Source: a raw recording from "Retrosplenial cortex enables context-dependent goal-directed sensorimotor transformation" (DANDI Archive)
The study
Thirsty head-fixed mice learn to lick for water within 1 s of a 3 ms deflection of one whisker, but only while one of two background noises plays (they alternate every 20 trials). Licking after a tone is always rewarded. The authors ask how context changes the flow of cortical activity from sensation to movement.

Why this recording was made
It is one of many sessions, not chosen for what it shows. The left dorsal cortex of awake mouse RD051 is imaged by widefield fluorescence through the skull. GCaMP6f in layer 2/3 excitatory neurons (line inferred) is brighter with more population calcium; blood volume also alters brightness. One panel shows dF/F, from -1.8% (black) to +2.8% (white), relative to each pixel's 25th percentile, without haemodynamic correction. Anterior is right, lateral up, midline along the bottom. Single cells are not resolved. The 200 frames span 0 to 29.85 s, each averaging 15 raw frames (about 0.15 s); pixels 27.8 µm. Pink noise plays (whisker not rewarded). Whisker deflections at 2.9, 10.8 and 21.0 s, each without a lick response; other movements are not listed. The caption warns of flicker outside the brain at top right; the bright streak in the supplied frames is at top left and is not identified.

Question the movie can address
Does cortical fluorescence change around whisker deflections in the unrewarded context and, if so, where and when?

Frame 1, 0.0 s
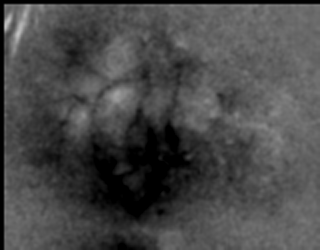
The left dorsal cortex is a sheet of sensory, motor and association areas, and layer 2/3 excitatory neurons probably provide most of its GCaMP6f signal. When many of them fire together, calcium enters and the local fluorescence rises. A whisker deflection normally travels through brainstem and thalamus to the contralateral barrel cortex, then within tens of milliseconds to secondary somatosensory and whisker motor cortex. In trained mice, further spread to frontal and licking-related motor areas can accompany the decision to lick. Here pink noise tells the mouse that the whisker earns nothing, so the test is whether the sensory response survives and how far it travels. At 0.15 s per frame, the order of those early steps will be blurred.

No deflection has come yet, but the cortex is not uniform. A deep dip is centred on medial sensorimotor and parietal cortex, probably limb and trunk areas, with a shallower one at retrosplenial cortex. Separate patches near the approximate sites of whisker and tongue/jaw somatosensory cortex sit modestly above their baseline, so barrel cortex can be brighter than its surroundings without a stimulus. Such patterns are common in awake mice, where spontaneous activity, arousal and movement modulate areas together. Dark branching vessels cross the dip, and without haemodynamic correction a larger blood volume could explain much of it. One frame cannot separate these causes, so this is a starting state, not a response.

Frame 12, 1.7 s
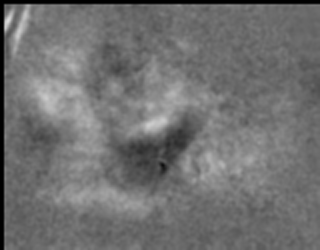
Cortical fluorescence is changing strongly with no whisker input, since the first deflection is still more than a second away. The patches near whisker and tongue/jaw somatosensory cortex fade within about 0.3 s, and by 0.6 s a deep dip covers most of the dorsal cortex. Recovery is slower: a posterolateral patch and a small lateral-central one emerge by 1.4 s, the latter brightens sharply at 1.5 s, then posterior and posteromedial cortex and a strip beside the remaining dip rise by 1.7 s.

GCaMP6f can follow a drop in firing within a few hundred milliseconds, so the patches probably lost synchronous activity. The broader, slower dip could largely reflect blood volume: dark vessels cross it at first, and faint displacement-like features at the anterolateral margin at 0.6 s suggest that the mouse moved. The compact later patches more probably mark renewed spontaneous or movement-related firing.

The lingering dip sits over medial sensorimotor cortex, lateral to the brightened posteromedial band. Any whisker response must stand out from these swings.

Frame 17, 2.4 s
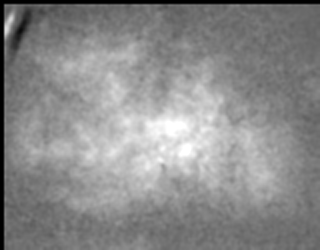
Before any whisker deflection, cortical activity shifts from posterior areas to a surge across sensorimotor cortex. A posterolateral focus, possibly in visual or neighbouring association cortex, peaks at 1.8–1.9 s; activity then extends medially and toward central cortex by 2.1 s, and the posterior signal weakens by 2.2 s. Meanwhile the central dip fills gradually, then between 2.2 and 2.4 s much of the dorsal cortex brightens, most strongly around the earlier strip and within the former dip, probably limb or trunk sensorimotor cortex.

Speed alone does not prove firing, because in a calcium-insensitive GFP mouse from this study broad fluorescence can also change by about 1% in 0.15 s. The compact central peak, which exceeds the display range, is better evidence that many layer 2/3 neurons fire together. A limb or body movement, or a burst of arousal, could drive the surge, but behaviour is not shown. The deflection at 2.9 s will therefore reach an already active cortex, so brightness alone cannot identify a whisker response.

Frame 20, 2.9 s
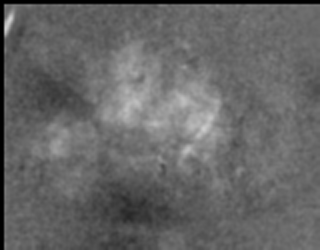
The sensorimotor surge was a brief burst. Fluorescence falls over most of the cortex by 2.5 s and is near baseline in many areas by 2.7 s, so the extra firing probably ended within one or two frames, leaving calcium to clear and GCaMP6f to dim. Activity then breaks into separate regions: a lateral-central patch, possibly including barrel cortex, is present by 2.7 s and extends laterally by 2.9 s as a posterior patch brightens. Meanwhile posterolateral cortex dims, and a dip near the midline starts by 2.5 s and deepens. Reduced firing could explain both dips, but blood volume rising after the surge could contribute.

The lateral patch cannot yet be called a whisker response: it began before the deflection, and the current frame falls at the deflection time, perhaps too early for much sensory signal. The thin curved lines that outlast the surge follow vessel-like paths, so they are probably vascular or motion signals rather than neuronal activity.

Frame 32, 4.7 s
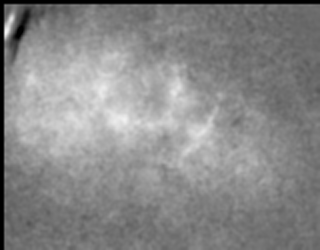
Whisker somatosensory cortex gives a plausible but small response. In the first two frames after the deflection, 3.0 and 3.1 s, a compact focus sharpens at the approximate whisker S1 site, within tissue that was already active, rising about 0.6% above its immediate surroundings before fading into diffuse signal by 3.5 s. That timing and place suit thalamic input exciting layer 2/3 neurons, but one event in such restless cortex cannot exclude ongoing activity. Secondary whisker somatosensory cortex, which usually responds with S1 (PMC8285666), shows no matching focus, and whisker motor and frontal cortex brighten only faintly, in keeping with the absence of a lick. Cortex near the tongue/jaw S1 site strengthens at 3.3–3.5 s, partly masked by a vessel-like line.

The larger events come later. Posterolateral cortex brightens at 3.8 s, drops back to a small medial focus by 4.1 s, then surges at 4.3 s while central cortex dips. By 4.7 s its peak has softened and activity extends across lateral and central cortex. This repeats the posterior-then-sensorimotor order seen before the deflection, so spontaneous or movement-related activity is likelier than a delayed whisker response. Blood volume may add to the broad signal.

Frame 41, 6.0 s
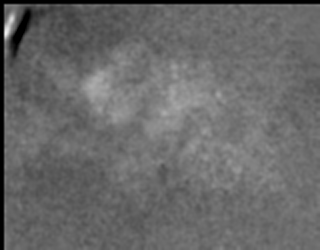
Whisker somatosensory cortex produces the most intense local event so far about 2.5 s after the deflection, much too late for a direct whisker response. Broad activity across posterior and lateral-central cortex softens by 5.1 s, then by 5.4 s an intense crescent lights up over the approximate whisker S1 site and toward S2, with a weaker focus posteromedially. The crescent persists at 5.6 s, shrinks to a medial remnant by 5.7 s and is faint by 6.0 s. Its peak exceeds the display range, so its true size is unknown.

Such a rapid, local rise and fall suits a brief synchronous burst in layer 2/3 of barrel cortex and its borders. Self-generated whisking or another movement could drive it, as could internal activity. Barrel cortex can therefore fire much more strongly on its own than it did just after the deflection. Posterolateral cortex then dips below baseline, through reduced firing, delayed blood-volume increase, or both. The vessel-like line fades alongside the broad signal, in keeping with a vascular or motion contribution.

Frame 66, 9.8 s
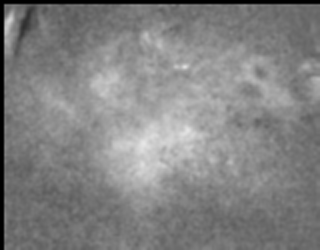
The cortex keeps switching between activity patterns with no whisker input, and one switch accompanies a probable movement. At 6.6 s a focus between whisker S1 and S2 and a weaker posteromedial strip surround a dim region; by 6.9 s that region has joined a strong lateral-central rise, which is fading by 7.2 s. By 7.8 s much lateral and posterolateral cortex lies below baseline, sparing a small central island. Posteromedial and posterior patches return strongly by 8.0–8.1 s. At 9.2 s a compact posterior focus and one near tongue/jaw S1 flank a dip at whisker S1 and S2.

At 9.5–9.6 s activity then rises across limb, trunk and frontal sensorimotor cortex while bright and dark displacement-like features appear at the lateral and anterolateral margins. The head or tissue probably shifted, so the cortex may be commanding or sensing a movement. By 9.8 s the features fade while central-to-medial cortex stays active.

Shifting groups of co-active layer 2/3 neurons probably drive the local foci; blood volume could deepen the broad 7.8 s dip. The next deflection, at 10.8 s, may again meet an unsettled baseline.

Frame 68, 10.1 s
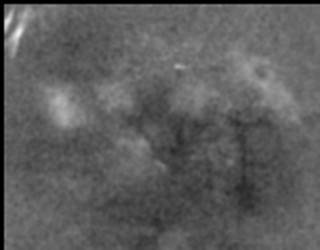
The burst in central-to-medial cortex ends as visual or neighbouring association cortex becomes more active. By 9.9 s the burst has shrunk to its posterior part, and by 10.1 s only a faint remnant is left, so the layer 2/3 neurons there probably stopped firing together and GCaMP6f dimmed as calcium cleared. Over the same 0.3 s, a faint posterior strip strengthens into a compact focus. These opposite changes argue against a uniform change in illumination and suggest local shifts in firing. Here posterior activity grows as sensorimotor activity fades, which weakens the idea of a fixed posterior-then-sensorimotor order.

Anteromedial cortex falls below baseline, and dark, vessel-like lines sharpen within it. Coming about half a second after the probable movement, this dip may owe much to rising blood volume as well as to reduced firing. The faint anterolateral band that remains has the same ring-like detail as the displacement features, so it is probably an optical remnant rather than neuronal activity. Two weak lateral-central patches flank the dip. With 0.7 s left before the next deflection, none of this can be whisker-evoked by it.

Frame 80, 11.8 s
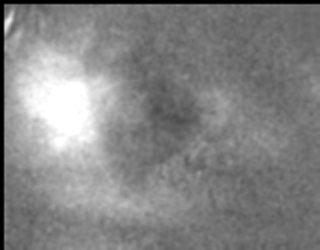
The second deflection, at 10.8 s, reaches a cortex rebounding from a deep lull and gives no clear whisker response. By 10.2 s nearly all dorsal cortex has fallen below baseline, with vessels standing out dark, as expected if blood volume rises after the probable movement and firing drops. Posterolateral cortex recovers by 10.4 s while a central-to-anterior dip deepens, and by 10.7 s posterior cortex and a lateral-central strip are active.

In the frame that begins at the deflection, a compact tongue/jaw S1 focus and the posterior patch are brightest and an edge feature suggests slight movement. By 10.9 s whisker S1 has risen by almost 1%, but S2, frontal and posterior cortex rise too, and no isolated focus like that of 3.1 s appears. Sensory input may contribute, but rebound or movement is equally plausible. The posterior patch lasts until about 11.3 s.

By 11.6 s whisker S1 and nearby lateral-central cortex fall below baseline, through reduced firing, local inhibition or blood volume. Posterior cortex, probably visual, then surges past the display limit by 11.8 s, with a weaker band curving along posteromedial cortex. Coming about 1 s after the deflection, this surge is too late for direct whisker input; movement, arousal or internal activity is likelier.

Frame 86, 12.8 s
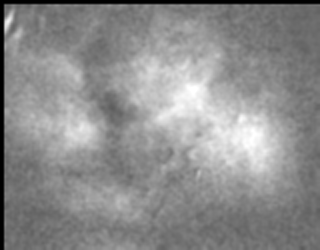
Tongue and jaw areas become active together while whisker cortex between them and posterior cortex stays dim. The posterior surge contracts to a medial focus by 12.2 s but remains active throughout. A lateral-central patch and a weaker anteromedial one rise together at 12.0 s, then fade by 12.3 s. The pair returns at 12.4 s and strengthens until a bright bridge joins them at 12.8 s.

At the peak, the lateral member lies near the approximate site of tongue/jaw somatosensory cortex and the medial member between tongue/jaw motor and anterolateral motor cortex. The pair is therefore probably an orofacial sensorimotor network, and jaw, tongue or licking movements are candidate drives, although no movement is reported. Whisker S1 and whisker motor cortex are much weaker. At 2 s after the deflection, this is too late for direct whisker input. It also shows that frontal cortex can signal strongly here, so its faint rise just after the first deflection is not simply poor detection.

The dip at whisker S1 deepens within about 0.15 s at 12.6 s, then shrinks, favouring reduced firing over blood volume alone.

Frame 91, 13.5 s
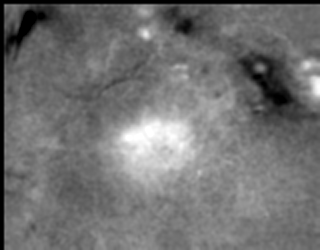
Central cortex fires a strong, compact burst as the head or tissue probably shifts, a clearer case than at 9.5–9.6 s of activity accompanying movement. The orofacial pair collapses first: the anteromedial partner largely fades by 12.9 s and the lateral one by 13.1 s, while posterior activity outlasts both. At 13.2 s a diffuse central rise begins, and sharp bright and dark features appear at the lateral and anterolateral margins, then persist. Those features look like displacement or a change in optical path rather than neuronal signal.

The burst is different: it brightens smoothly at 13.3 s, then intensifies within about 0.15 s at 13.5 s, partly where cortex was dim at 12.9 s. This suits synchronous layer 2/3 firing, probably in limb or trunk sensorimotor cortex responding to or commanding a body movement, though behaviour is not shown. The anterolateral darkening should not be read as inhibition. At 2.7 s after the deflection, direct whisker input is unlikely.

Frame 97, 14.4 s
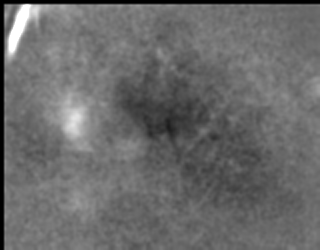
The central burst ends as the displaced head or tissue probably moves back, though not fully to its former state. The burst holds through 13.7 s, dims at 13.8 s, breaks into two foci by 14.0 s and leaves only a weak posterior remnant by 14.1 s, as expected if synchronous layer 2/3 firing stops and GCaMP6f dims as calcium clears. The displacement features at the lateral and anterolateral margins are largely gone by 14.0 s, while the foci persist, but the streak at the posterolateral edge stays brighter than before. This supports a neuronal burst accompanying a movement, rather than a burst created by displacement, but cannot show which drove which.

Activity then reappears posteriorly: a compact focus, probably in visual or neighbouring association cortex, emerges at 14.3 s and sharpens by 14.4 s. Meanwhile central cortex falls below baseline, with a patchier dip reaching anteromedially. The dip overlaps the burst site only partly, and its core lies farther anterolaterally, toward tongue/jaw somatosensory cortex. Its deepening within about 0.15 s suggests reduced firing, but a sharp dark vessel-like line makes rising blood volume a likely contributor.

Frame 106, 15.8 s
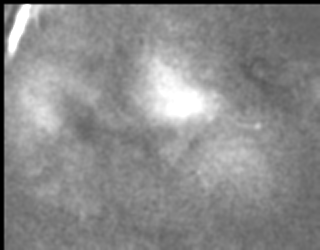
Tongue/jaw somatosensory cortex fires a burst with no whisker input, about 5 s after the last deflection and 5 s before the next. The lateral-central burst goes from weak, diffuse signal at 15.6 s to beyond the display limit at 15.8 s. A rise so fast and compact is hard to explain by blood volume, so many layer 2/3 neurons probably fired together. A weaker patch near frontal orofacial cortex accompanies it, resembling the linked pair of 12.0–12.8 s. This recurrence supports coupled tongue/jaw sensorimotor areas, and an orofacial movement could drive them; faint line-like features anteriorly hint at slight movement.

Before this, the central dip deepens by 14.7 s, contracts from 15.0 s and largely fills by 15.6 s. Its persistence and sharp vessel-like core suggest raised blood volume added to reduced firing. Around it, activity changes faster: a broad posterior rise at 14.7 s drops within about 0.15 s, then posteromedial cortex (15.0 s), whisker S1 and nearby S2 (15.3–15.5 s) and a curved posterior strip (15.6 s) brighten in turn. Barrel cortex thus rises without a deflection just before its orofacial neighbour.

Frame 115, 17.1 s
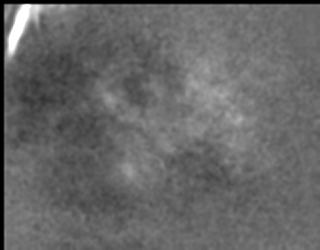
The burst moves from tongue/jaw to whisker somatosensory cortex, again with no whisker input. At 15.9 s it has two saturated foci, one between the two areas' sites and one closer to whisker S1, while its frontal partner and posterior cortex strengthen. By 16.2 s the original orofacial focus has faded, but the frontal patch is still broad. This supports coupled orofacial areas, though their activity does not end together.

The whisker S1 focus persists, moving slightly medially, and is the strongest site at 16.5 s, when the original burst site has fallen to near baseline. S2 joins it at 16.1–16.4 s. A second, more medial focus appears at 16.6 s, perhaps in limb or parietal cortex. Different layer 2/3 populations are probably firing in overlapping succession, and self-generated whisking is a candidate for the barrel-cortex part.

Posterolateral cortex drops between 16.5 and 16.8 s, fast enough to suggest reduced firing. By 17.1 s the dip has broadened across posterior cortex, and a separate one has formed where the frontal patch was. Coming about 1 s after activity peaked, these wider dips probably include a delayed blood-volume increase.

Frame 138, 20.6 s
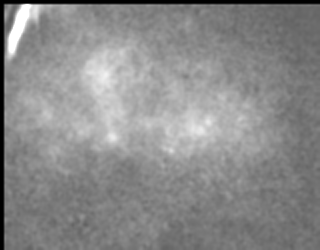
The cortex passes through a deep, broad lull and then reactivates region by region, all without whisker input. The lull is broadest at 17.3 s, covering much of posterior and lateral cortex, and by 17.7 s its deepest part lies over whisker S1, where the burst had just ended. Most of it fills by 18.3 s, but whisker S1 dims again at 18.6–18.8 s. The quick changes suggest a shared pause in layer 2/3 firing, while the return of dimming at the former burst site leaves room for a delayed blood-volume increase.

Posterior cortex, probably visual, recovers alongside an oblique lateral-central to anterior band. The posterior activity persists through 19.4 s, while the band breaks into separate patches. By 20.0 s a posteromedial strip, perhaps retrosplenial or medial visual cortex, is strongest, and active areas curve around a central dip. At 20.6 s the strip is gone and two regions are active together: whisker S2 with adjoining S1, and tongue/jaw sensorimotor cortex. The frontal orofacial partner is weak, so this is not the earlier pair. Whisking or arousal could drive it, but behaviour is not shown. The deflection at 21.0 s may therefore meet barrel cortex that is already active.

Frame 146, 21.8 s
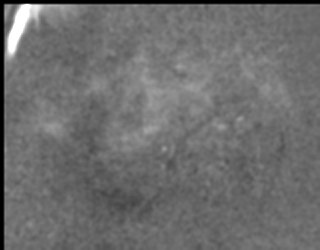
The third deflection, at 21.0 s, reaches a sensorimotor burst that is already breaking up, so any whisker response is again hard to isolate. The lateral patch near whisker S2 peaks at 20.7 s and has weakened by 21.0 s. In the frame that begins at the deflection, a compact focus stands out at whisker S1, almost exactly where the 3.1 s focus lay. At 21.1 s most surrounding activity has collapsed while this focus remains, so it gains contrast even though its own brightness falls, and it weakens by 21.3 s. Whisker input to barrel cortex could have started or sustained it. It may equally be the last remnant of the burst, since the same site lit up without a deflection at 16.5 s.

A brighter, separate focus at tongue/jaw S1 appears within about 0.15 s at 21.3 s, suggesting synchronous layer 2/3 firing. Spread from barrel cortex is possible, but posterior cortex rises too, so movement or arousal is equally plausible. An oblique central band and a weak anterolateral strip follow at 21.6 s. By 21.8 s activity is weak, with a posteromedial dip and vessel-like lines that suggest some blood-volume contribution.

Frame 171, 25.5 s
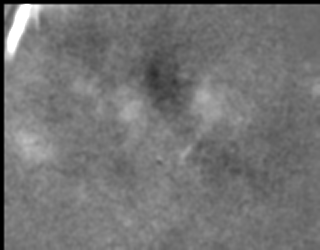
Cortical activity alternates between posterior and sensorimotor areas, with no new whisker input. By 22.1–22.2 s a dip spreads over posterior cortex and then settles on whisker S1 and S2. A weak oblique band crosses it at 22.4 s, a lateral-central patch flares at 22.7 s, and posterolateral and central patches remain at 22.9 s. By 23.7 s a posterior focus, probably visual or parietal, is bright while much of lateral-central cortex sits below baseline. A small patch grows inside that dip, then bursts past the display limit at 24.2 s near tongue/jaw somatosensory cortex, with a weaker frontal band that again resembles the orofacial pair. Such a reversal suggests a pause in layer 2/3 firing followed by synchronous firing. More than 3 s after the deflection, an orofacial movement or arousal is a likelier drive than direct whisker input.

By 24.9 s a dip occupies the burst site; at 25.5 s it is more compact and darker, while cortex on either side becomes modestly active. Reduced firing probably starts it, but its persistence and close match to the burst site suggest a delayed local blood-volume increase too.

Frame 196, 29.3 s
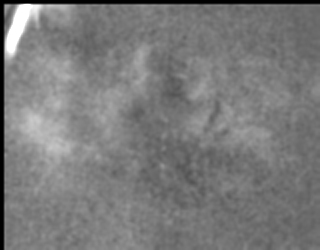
The cortex alternates between strong local bursts and a broad lull, more than 4 s after the last deflection. The central dip fills by 26.1 s as posterior and lateral-central cortex brighten, and by 26.7 s a strong burst covers much of its site and tongue/jaw somatosensory cortex. So quick a reversal favours paused firing as part of the dip's cause.

By 27.3 s much of posteromedial, central and anteromedial cortex is below baseline, but a patch at whisker S1 stays active. By 28.1 s the dip has contracted anteriorly around a dark vessel-like core, where blood volume probably contributes. At 28.5 s foci flare near tongue/jaw S1 and at whisker S1, and by 28.7 s the whisker focus exceeds the display range; it fades by 29.3 s as posterior cortex stays modestly active. Frontal orofacial cortex brightens only weakly with both bursts, so the orofacial pair is not tightly coupled.

These spontaneous or movement-related bursts exceed anything in the first half second after the three deflections. Compact foci at whisker S1 followed the first and third but not clearly the second, so there is no consistent whisker response; averaging many trials could reveal one.

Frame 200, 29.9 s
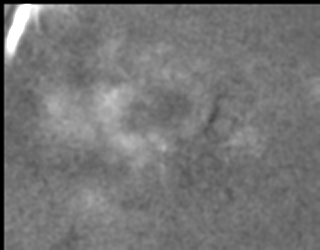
Central cortex falls quiet as a band along its posterior edge fires, almost 9 s after the last deflection. The dip, between whisker and tongue/jaw somatosensory cortex, deepens within about 0.15 s at 29.4 s, while small foci appear beside it and posterior and posteromedial patches brighten. By 29.6 s the band is strongest, especially its medial part, then it weakens by 29.7 s. The dip partly fills, deepens again and shrinks by 29.9 s, leaving modest activity curved around it.

Such quick reversals favour changing layer 2/3 firing, with local inhibition a possible cause of the dip. The dark vessel-like line anterior to it persists throughout, so blood volume or slight motion probably contributes there. The band runs through whisker S2 and S1 and on into limb or parietal cortex, so whisking, arousal or internal activity could drive it.

Barrel cortex is therefore still lighting up by itself at the end of the recording. A small whisker-evoked rise would be hard to tell from such events in single trials, so the lack of a consistent response after these three deflections does not establish that none exists.

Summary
The dorsal cortex is a sheet of connected areas. GCaMP6f brightens where many layer 2/3 excitatory neurons fire together, and blood volume and slight motion add slower or vessel-shaped signals. Throughout these 30 s of pink noise, the cortex was rarely quiet. It began with a deep, vessel-marked dip over medial sensorimotor cortex, then surged across sensorimotor cortex at 2.4 s, before any deflection. Strong bursts followed in whisker S1 (5.4, 16.4 and 28.7 s), posterior cortex (11.8 s), tongue/jaw areas (12.8, 15.8, 24.2 and 26.7 s) and limb or trunk cortex during probable movement (9.5–9.6 and 13.5 s). Broad lulls came at 10.2 s, after the first of those movements, and at 17.3–17.7 s. The recording ended with activity curved around a central dip.

Many local changes took about 0.15 s. In calcium-insensitive GFP mice from this study, broad fluorescence can change as quickly, but compact bursts are rare outside obvious movement, so the compact events are the best evidence for firing. Spontaneous activity, whisking, orofacial or body movements, or arousal probably drove them, but behaviour was not shown. Area names come from approximate atlas positions.

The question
The movie answers this only partly. Fluorescence does change around the deflections, but no change can be assigned securely to the whisker. After the first (2.9 s), a small focus sharpened at whisker S1 at 3.0–3.1 s, about 0.6% above its surroundings, within tissue already active by 2.7 s. After the second (10.8 s), whisker S1 rose by almost 1% by 10.9 s, but with much of the cortex, on rebound from a lull and with a sign of movement. At the third (21.0 s), a focus at nearly the same place as the first outlasted a collapsing burst and faded by 21.3 s, when a separate tongue/jaw focus appeared. Changes of similar size occurred at whisker S1 without deflections. Early whisker motor spread was faint or absent. Three trials, no rewarded-context comparison and 0.15 s frames cannot exclude a response or show its sequence or context dependence.

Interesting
1. Tongue/jaw somatosensory cortex and frontal orofacial cortex often brightened together without whisker input (12.0–12.8, 15.8, 24.2 s), but not tightly (16.2, 26.7, 28.5 s). Once the shared cortex-wide signal was removed, these areas still rose and fell together, whereas whisker S1 followed S2 and not whisker motor cortex. Jaw or tongue movements could drive the orofacial pair. Confidence: moderate for co-activity, moderate to low for identity. Test: map both areas, film the face, and silence one while imaging the other.

2. Sensorimotor cortex often dipped below baseline beside active areas or after bursts (12.6, 17.7–18.8, 23.7–25.5, 29.4 s), sometimes exactly where a burst had been. Paused firing or local inhibition could start these dips, with blood volume prolonging some. Confidence: moderate that firing contributes, low for inhibition. Test: add a calcium-independent reference channel and record excitatory and inhibitory neurons there.

3. Limb or trunk cortex burst twice with displacement-like features at the cortical margins (9.5–9.6 and 13.5 s), and the second burst's foci outlasted them. It could be movement command or sensory feedback. Confidence: moderate for association with movement, low for direction. Test: align many such bursts to body video and muscle recordings at the raw frame rate.

